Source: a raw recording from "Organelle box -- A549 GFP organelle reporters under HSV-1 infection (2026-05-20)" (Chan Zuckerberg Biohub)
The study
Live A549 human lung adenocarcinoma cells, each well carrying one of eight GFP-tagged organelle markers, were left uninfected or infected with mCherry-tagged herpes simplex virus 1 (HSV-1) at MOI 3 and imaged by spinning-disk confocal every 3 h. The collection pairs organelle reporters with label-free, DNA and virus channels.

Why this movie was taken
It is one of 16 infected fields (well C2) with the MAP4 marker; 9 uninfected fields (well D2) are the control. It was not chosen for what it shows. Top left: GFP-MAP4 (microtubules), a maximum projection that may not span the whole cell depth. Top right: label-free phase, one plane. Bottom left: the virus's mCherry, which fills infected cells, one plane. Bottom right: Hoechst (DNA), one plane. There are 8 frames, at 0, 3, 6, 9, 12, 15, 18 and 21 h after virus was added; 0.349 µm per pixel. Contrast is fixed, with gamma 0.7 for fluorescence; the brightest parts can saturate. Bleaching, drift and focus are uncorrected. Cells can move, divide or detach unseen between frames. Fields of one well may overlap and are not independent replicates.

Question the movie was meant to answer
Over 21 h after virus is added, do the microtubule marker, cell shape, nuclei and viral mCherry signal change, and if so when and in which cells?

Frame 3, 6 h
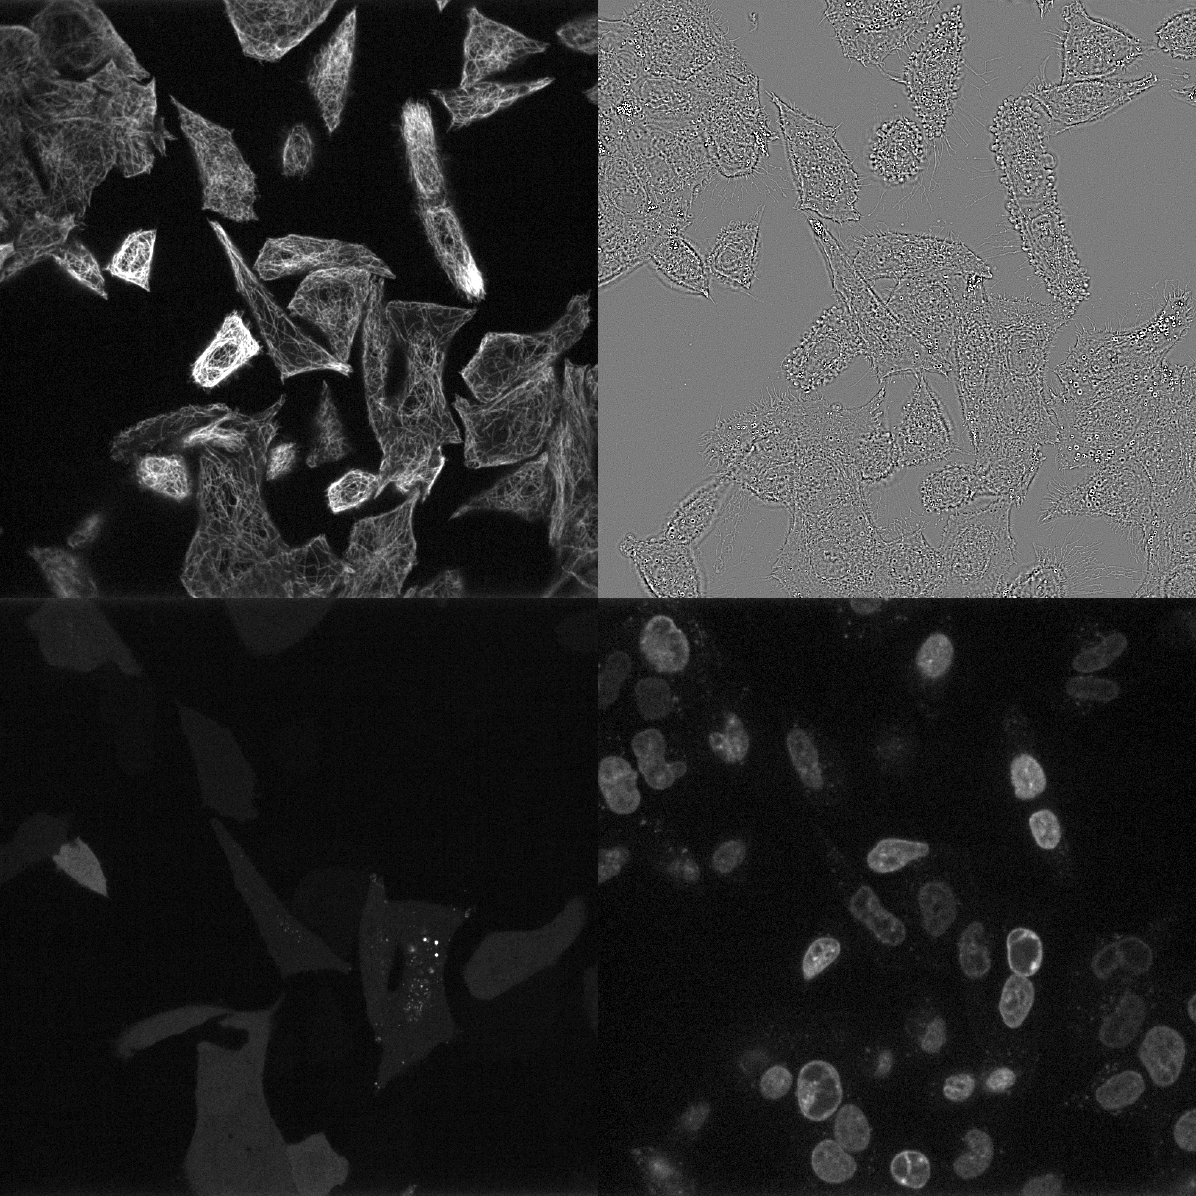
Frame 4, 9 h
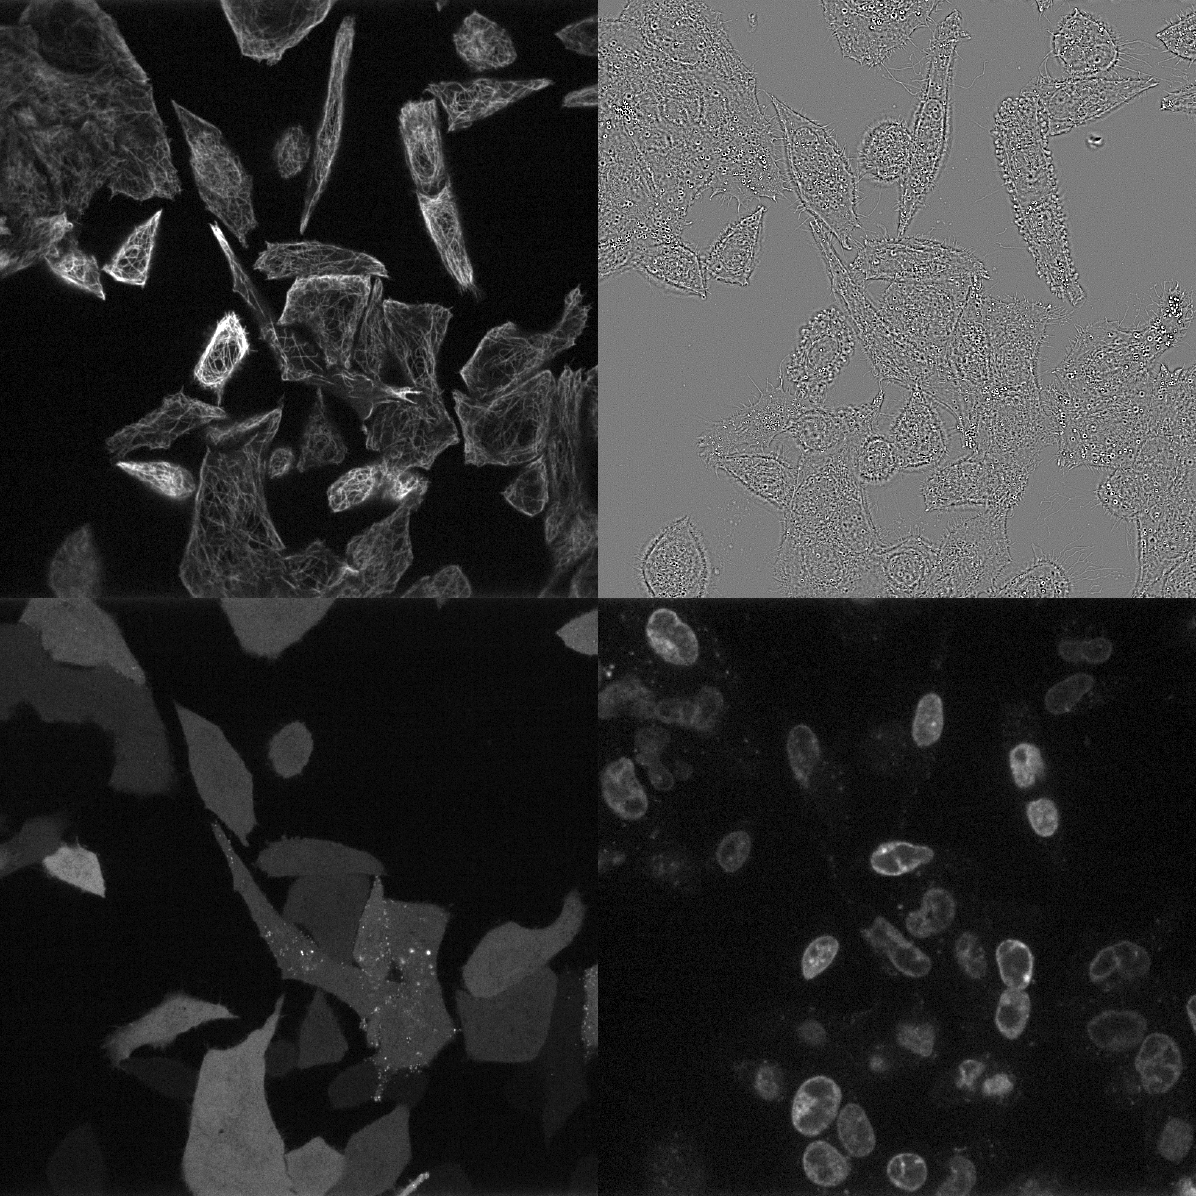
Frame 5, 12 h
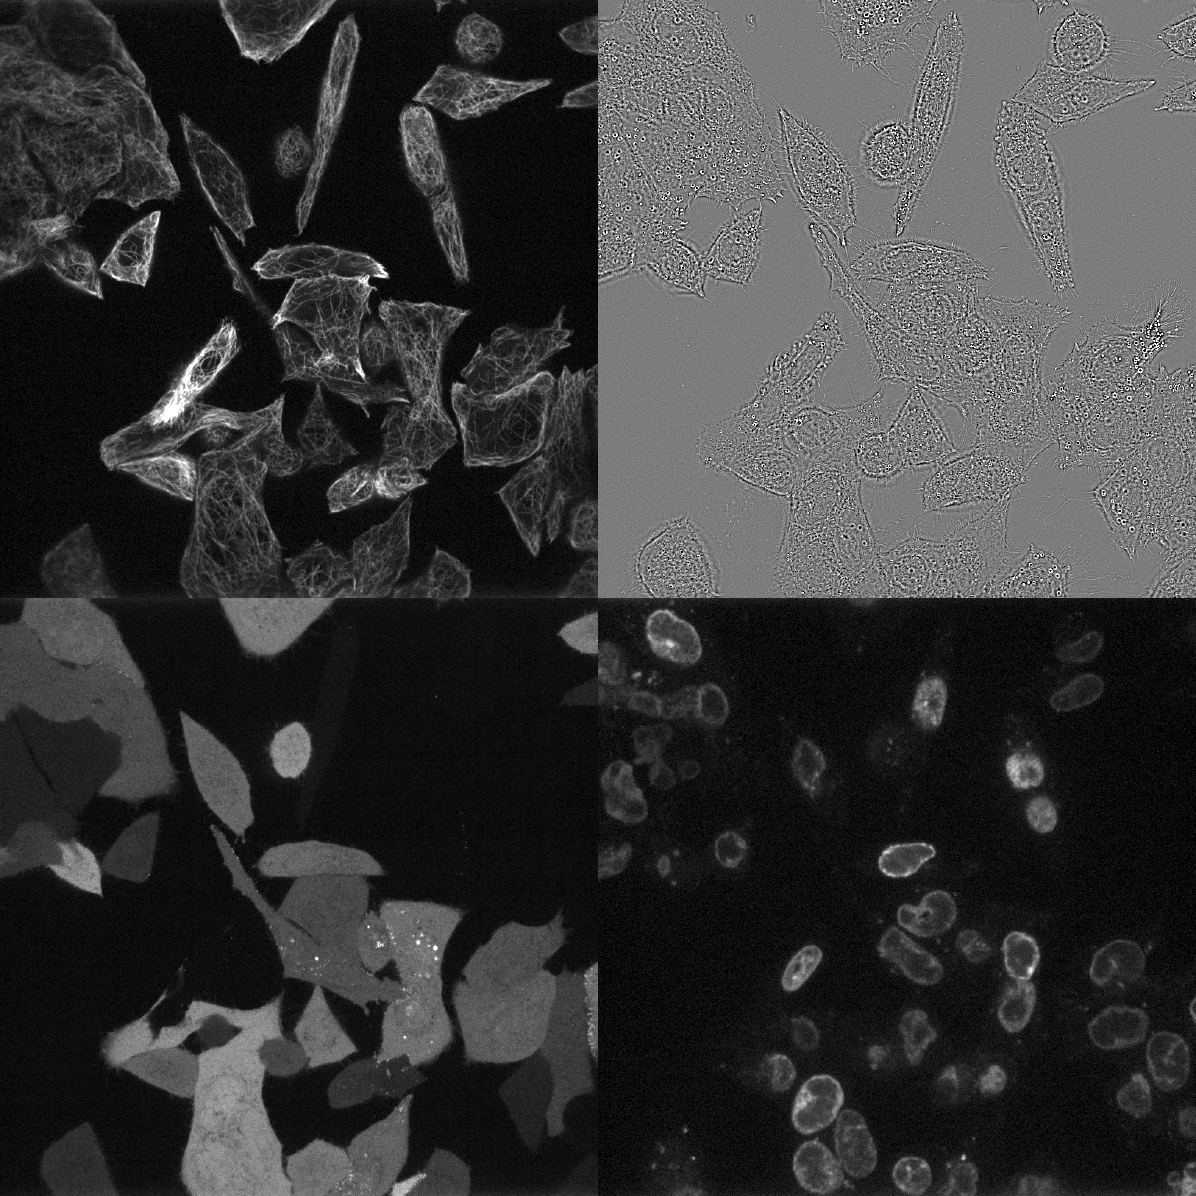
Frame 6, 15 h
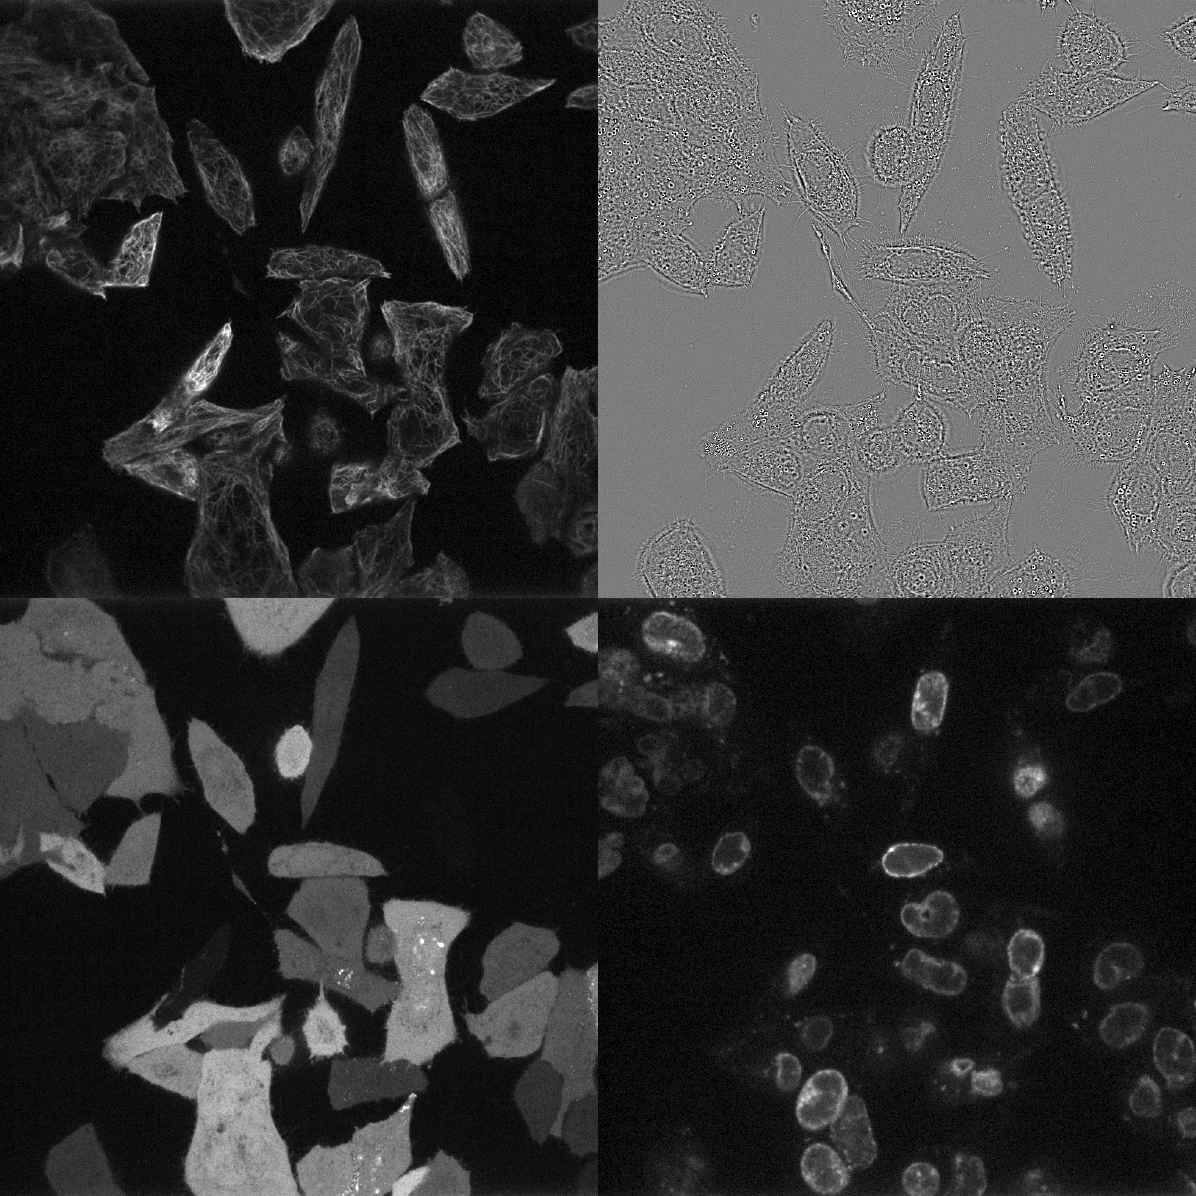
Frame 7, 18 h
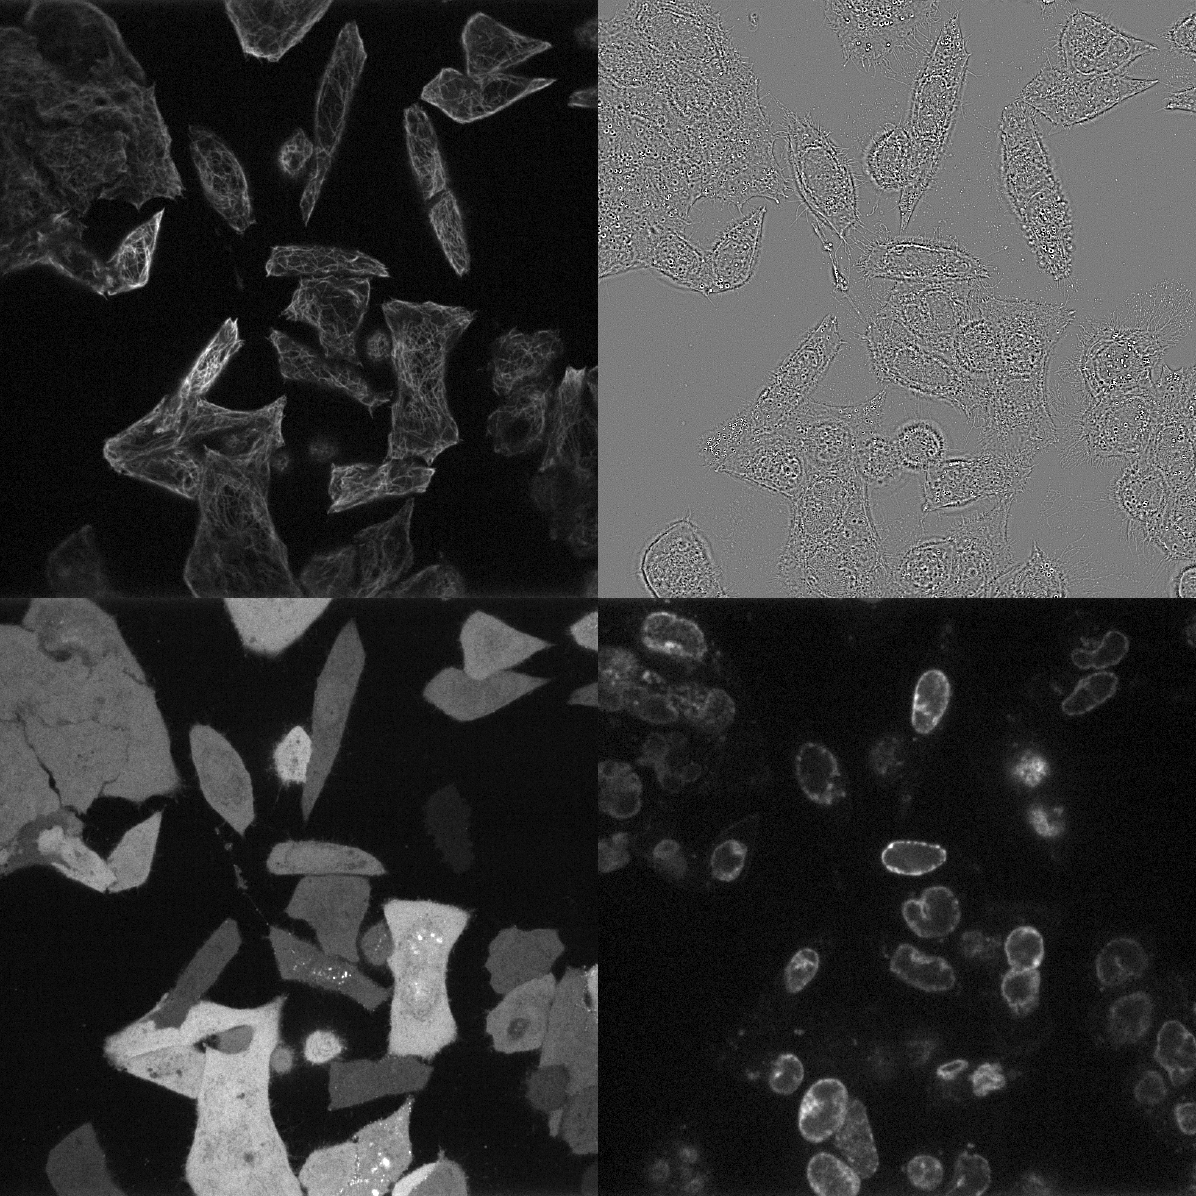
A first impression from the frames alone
Discrete mCherry puncta form early in a few touching cells and persist for at least 15 h. Seen: bright puncta are present at 6 h while diffuse mCherry is still dim. They lie in a few adjoining central cells, cluster more tightly in the elongated cell later, and remain at 21 h. Several cells with equal or brighter diffuse mCherry lack comparable puncta, so they do not simply follow expression level. The background describes mCherry only as filling infected cells. Inference: they could be lysosomes or autophagosomes holding acid-stable mCherry, protein aggregates, uptake of material from a neighbour, or assembly structures if the mCherry is fused to a viral protein. Their restriction to touching cells suggests a shared history or exchange, and the two brightest holders diverge in diffuse mCherry later.

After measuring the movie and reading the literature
Herpes mCherry forms nuclear foci in some cells
In about a fifth of the scored herpes-infected nuclei at 12 h (42 of 193, one well) the red viral label forms bright spots, and in five of six hand-picked punctate cells these were clearly concentrated in or over the nucleus in at least one frame; why is untested.

First, what is missing: the record does not name the mCherry construct, and there is no capsid or lysosome stain and no mCherry z-stack. The cause of the spots is untested, and everything comes from one infected well.

The spots are real. None is counted at 0 or 3 h; by 6 h the two-nucleus body has 28, the brightest saturated, while its cytoplasm is barely above background. They recur in all three other infected movies and not in two uninfected ones. At 12 h, 42 of 193 scored positive nuclei belong to punctate cells. Spot number does not rise with diffuse signal. The claim that spots are confined to touching cells fails: isolated cells carry them, and clustering tests are inconsistent and inflated.

What changes the reading is place. Overlaid on Hoechst, many bright foci lie inside nuclei. In six hand-picked cells the nuclear share of punctate signal exceeded the nuclear share of area in all 13 measurements: 97% against 48% at best, but 57% against 46% in one cell and 78% against 73% at the last time in another. A pooled test over four fields gives only a small excess, absent for strong spots at 6 h and for weak spots at 12 and 15 h. So nuclear foci are clear in some cells, not a rule for every spot. Fine beads also outline cell borders in two fields. Both panels compared are single planes, so projection did not create this, though axial blur could misplace some spots.

In the two-nucleus body punctate signal stays flat while the cytoplasm brightens 21-fold, so the foci are not steadily draining it. One C_2_15 cell with a ring-like infected nucleus keeps cytoplasm at most 3.4 units above background while its foci grow about six- to ninefold. A freely soluble label should fill it. Infected fields also hold more tiny specks at 0-3 h, 31 in 8 frames against 2 in 4 uninfected, as incoming labelled particles, or debris, would give.

I infer, at about even odds, that some mCherry is joined to a structural protein assembling in the nucleus. Tagged VP26 makes nuclear aggregates at these hours. Against it, a late capsid protein should keep accumulating in the two-nucleus body, and spots coincide with brighter phase signal and later GFP excess, which fits inclusions or dense vesicles too. Soluble mCherry caught in inclusions is the main rival.

The foci resemble known biology of tagged HSV-1; what is left is a caution that mCherry here is not only a filler.

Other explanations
1. Soluble mCherry trapped in nuclear inclusions or protein aggregates, no structural tag: about 25%. For: nuclear position; cell-to-cell variation; phase panel is brighter at spots than offset controls at 9-21 h (e.g. 11.5 v 3.0 +/- 2.7 at 12 h), fitting dense bodies. Against: the one nearly unfilled cell.
2. Lysosomes or autophagosomes with acid-stable mCherry: about 12% for the main foci, more for cytoplasmic ones such as the cluster between the C_2_11 paired nuclei. For: mRFP/mCherry persists in lysosomes; the phase excess also fits dense vesicles; vesicles above or below a nucleus could look nuclear. Against: 97% nuclear at 6 h; no growth while diffuse rises 21-fold.
3. Uptake from neighbours or inoculum debris: about 8%. For: border beads, 0 h specks, the growing sum in an otherwise unfilled cell. Against: nuclear position; no visible donor bright enough by 6 h.
4. Autofluorescence, hot pixels, bleed-through or other: about 5%. Against: absent at 0-3 h and in uninfected movies; no GFP or Hoechst excess beyond scatter at 6-9 h. For: GFP excess at spots at 12-21 h (13.7 v 4.1 +/- 1.0 at 18 h), unexplained.
Projection: the foci are not a projection artefact, since mCherry and Hoechst are single planes. But axial blur or an offset between the channels' planes could misplace spots. GFP is a projection, so GFP-based cell outlines are approximate.

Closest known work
Nearest: PMC3432071 (opened; text only). Fluorescent VP26 fusions of HSV-1 give nuclear aggregates plus fine nuclear and cytoplasmic dots; with one GFP-VP26 strain 25% of nuclei had aggregates by 6 h and 70% by 10 h; mRFP-VP26 aggregates less. Same: nuclear location, timing, large and fine foci. Differs: deliberate tag, Vero and other cells, fixed, antibody-checked. Left as new: only that such foci occur in a minority of cells of this dataset, whose record describes a filling label.
PMC12716837 (opened): eYFP-VP26 puncta in nuclei, gM-mCherry in cytoplasm, particles between cells. Differs: two known tags, U2OS, cryo.
PMC7948757 (opened): gC-mCherry juxtanuclear then plasma membrane; not nuclear.
PMC3931630 (opened): mCherry persists in lysosomes; basis of rival 2.
PMC13399571 (opened): mCherry puncta overlapping LC3B and mCherry entering nuclei, reportedly by autolysosomes, in uninfected HeLa; a precedent for rivals 1 and 2, without virus.

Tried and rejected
Simple top-hat spot counts were dominated by cell edges; replaced by interior-only detectors. Cell segmentation from red levels merged neighbours. Join counts inconsistent and inflated. FWHM (0.8-0.9 um median at 6-9 h) unreliable from 12 h, with fits drifting to 1.1-2.4 um. The pooled nuclear test was positive but weak; I then chose clear cells by eye, which is a selected sample, and some of its nuclear masks are loose. First unfilled-cell measurement crashed and was rerun. Construct searches found nothing decisive; last search refused for quota.

